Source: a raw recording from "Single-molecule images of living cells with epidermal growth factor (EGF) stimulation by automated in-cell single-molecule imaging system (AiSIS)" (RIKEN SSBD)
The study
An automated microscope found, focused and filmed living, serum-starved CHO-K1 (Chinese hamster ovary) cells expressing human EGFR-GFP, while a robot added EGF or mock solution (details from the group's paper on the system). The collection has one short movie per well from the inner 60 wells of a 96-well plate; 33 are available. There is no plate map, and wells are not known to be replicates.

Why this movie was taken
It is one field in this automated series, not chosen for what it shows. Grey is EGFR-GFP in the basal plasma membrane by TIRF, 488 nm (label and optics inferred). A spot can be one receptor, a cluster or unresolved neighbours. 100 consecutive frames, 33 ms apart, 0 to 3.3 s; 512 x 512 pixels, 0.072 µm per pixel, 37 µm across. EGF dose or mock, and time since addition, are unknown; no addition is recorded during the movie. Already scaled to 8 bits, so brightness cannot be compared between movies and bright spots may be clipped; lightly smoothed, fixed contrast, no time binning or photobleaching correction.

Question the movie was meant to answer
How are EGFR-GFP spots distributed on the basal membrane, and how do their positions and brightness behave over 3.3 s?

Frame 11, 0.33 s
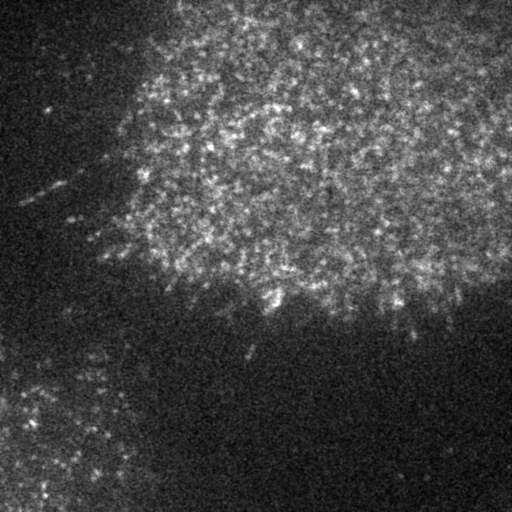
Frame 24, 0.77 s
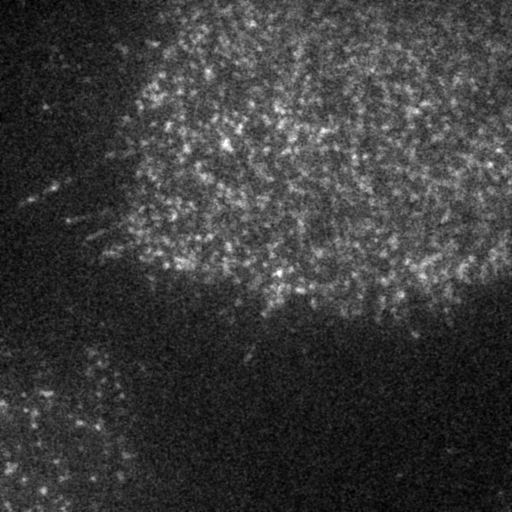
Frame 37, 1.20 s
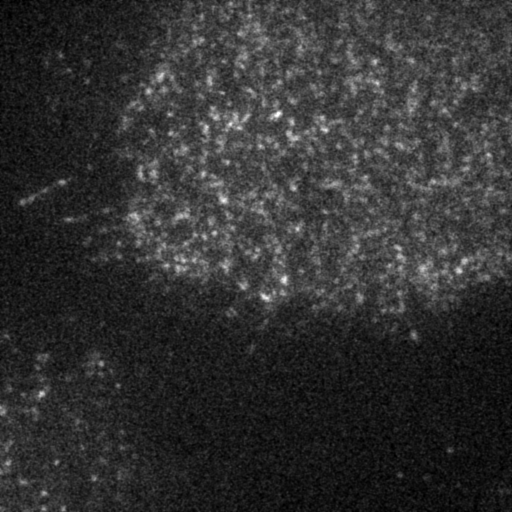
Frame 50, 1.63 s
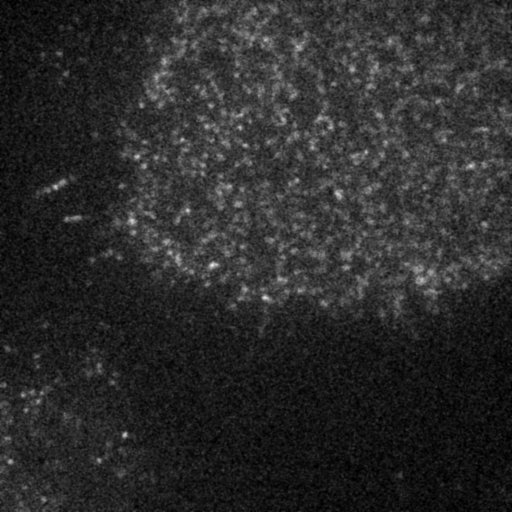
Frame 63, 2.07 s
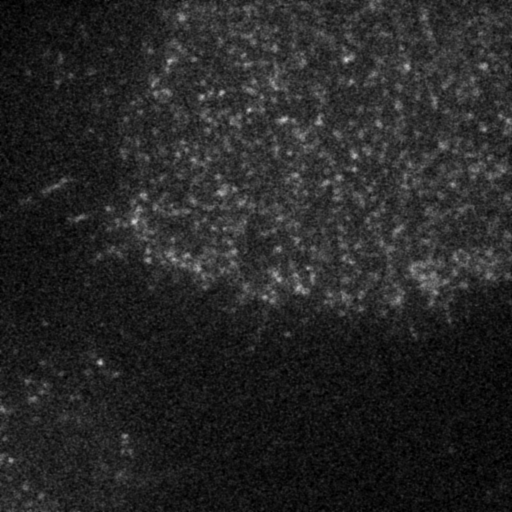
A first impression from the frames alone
Three interior places a few µm apart are occupied again and again, as fixed capture sites would be. Frames: by eye, spots recur at nearly the same three places, about 2-3.5 µm apart. One is occupied in most sampled frames from about 0.27 to 1.67 s, one at about 0.17, 0.47-0.53 and 0.83-1.30 s, and one from about 0.83 to 1.5 s and again, shifted by about 0.4 µm, from 1.67 to 2.07 s. The notes treat many of these as separate spots lasting a few tenths of a second. Inference: the receptor exchanges but the place stays, as expected for a clathrin-coated pit, adhesion rim or actin-bounded domain that recaptures receptor. Established: EGFR can gather in coated pits without ligand. Chance re-occupation is the main rival in so crowded a cell.

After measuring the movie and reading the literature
Receptor spots weakly favour places used before
In one crowded cell, receptor spots came back to 176 of 475 recently emptied places, against about 23% at nearby points, but the three places picked out by eye are mostly long-lasting or shifting spots, and nothing shows that receptors are exchanged at fixed traps.

Two tests the capture claim needs cannot be run: whether the receptor changes while the place stays, and whether a coated pit or adhesion lies there. There is one cell, no marker, no second movie and an unknown EGF dose.

The basal membrane is packed with EGFR-GFP, about 0.6 detected spots per square micrometre, so a 0.2 µm disc holds one about 8% of the time. Signal falls to about a third, consistent with bleaching, and drift is 0.2 px or less.

The three places can be found, though matching them to pixels is my inference. They do not look like three refilled traps. The first holds a spot in 82% of frames, nearly unbroken. The third holds one bright spot that fades as another grows 0.77 µm away, a moving cluster or a neighbour. Only one of three, near (295,135), is visited three times. Since 465 patches have two or more visits and 217 three or more, choosing a trio by eye from sampled stills could readily have produced the finding. The movie's mild smoothing and flat projection also merge neighbours.

Across the cell, return is modestly above chance. Displacing each tracked episode by 0.65-1.4 µm leaves two-visit area 1.2-1.5 times too low, over vacancies of more than 5, 7 or 14 frames and after static-pattern subtraction. Of 475 places empty for five frames, 176 were used again, 37% against 23% nearby and 26% after matching leftover signal; of 337 empty for ten, 93, 28% against 17%. The first reader's refutation is therefore not met cell-wide.

Several results speak against capture. The three-visit excess is not robust. Long tracks show no excess soon after ending. Vacated places keep a little signal, and the darkest, after ten empty frames, are re-used in 23 of 131 cases, no more than the overall null. Recurrent pairs sit within 72 nm and decline with time. Slow receptors or clusters that dim and are detected again would do this; so would exchange at a small domain. Topography and weak gain patterns may add.

The biology is familiar. The group's paper describes immobile and confined EGFR. The nearest paper opened reports short-lived sub-micrometre EGFR hot spots; another, EGFR immobilising and aggregating in coated pits even without ligand; a third, tetraspanin and clathrin confinement. In seven searches I found no report of this return statistic, but its size in one cell is all that remains new. I commit to persistence plus chance for the three places, and leave the cause of the weak cell-wide excess open.

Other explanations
Shares are for the cause of the cell-wide excess, after the 45% above.
1. Fixed capture sites with receptor exchange (coated pit, tetraspanin or actin domain): 20%. For: excess over vacancies >14 frames, surviving static subtraction, and with a 5-px surround empty. Against: small; 2 of the 3 named places do not behave so; darkest vacated places show no clear excess at 10 frames. Needs a marker or two-colour label: cannot be run.
2. Membrane topography in the evanescent field: 15%. Static subtraction argues against a constant relief; slow relief is not excluded.
3. Camera or illumination pattern: 10%. A fixed pattern exists in the dark area (correlation about 0.05 at all lags), but raw covariance there is 0.9-1.3 against 54-11 in the cell at lags 5-80, and the excess survives subtraction. A gain pattern of a few percent is possible.
4. Chance or imperfect null: 10%. Displacement does not preserve spot exclusion: the null has more one-visit area (33.9 vs 30.9%). Denser surroundings are not the reason: the ring density around used places is lower, 1.5 vs 2.0 spots.
Drift (<=0.2 px), duplicated frames and clipping are excluded as causes.

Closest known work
Nearest: PMC11701368 (opened, passages): sub-micrometre hot spots gathering several immobile EGFR for a short time after EGF, suggested as coated pits. Same: local places used by several EGFR detections. Differs: exchangeable labels and known EGF. 
PMC4648588 (opened, passages): EGFR alternates between free, confined and immobile states (immobile about 1 s after EGF), aggregates in clathrin-coated pits without needing ligand and escapes; has the clathrin marker this movie lacks. 
PMC6076334 (opened, passages): same group and cell type, immobile and confined EGFR; no site re-use in what I read. 
PMC10170156 (opened, passages): tetraspanin and clathrin nanodomains confine EGFR, with position-randomised controls. 
PMC2952625 (opened, only front matter returned), PMC5586345 (opened, no match), PMC9320997 and PMC8394669 (not opened). 
Left as new: only the size of a weak return excess in one cell.

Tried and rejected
Measurements against an excess or against capture:
- >=3 visits is not robust: 1.6 vs 0.96% in a check and 0.44 vs 0.21% in a check, but 0.19 vs 0.14 +/- 0.03% at gap >7, and after static subtraction 0.21 vs 0.15 +/- 0.03%, 0.08 vs 0.10%; a check gave 0.19 vs 0.14 +/- 0.05%.
- Long tracks (>=15 detections) show no excess at 8 and 12 frames (5.0 vs 5.2%, 5.3 vs 5.9%; about 100 tracks), nor at 12 and 25 frames with the 5-px radius.
- Strongest early sites with an empty middle block: 3.4 vs 1.7 +/- 1.2% (n = 116 grid points), not decisive.
- Darkest vacated places: 47 of 150 returned after 5 empty frames, but 23 of 131 after 10; 14 of 76 with the 5-px surround empty for 8 frames. Null was not recomputed for this subset.
- Simulated recapture does not give one consistent fraction: at least 30% of new episodes for all spots, about 15% for brighter spots.
- A check showed no excess (4.05 vs 4.19%). Discarded because whole-pixel positions lowered real occupancy only (0.071 vs 0.081); a check repeats it with sub-pixel positions and matched occupancy.
- Whole-pattern shift between blocks: 25.5 vs 15.3 +/- 1.2% (17.5 vs 10.7 +/- 1.2% with empty middle), includes persistence.
- A shifted static image as control gave about the same excess.
Not run: receptor exchange, marker, second cell.

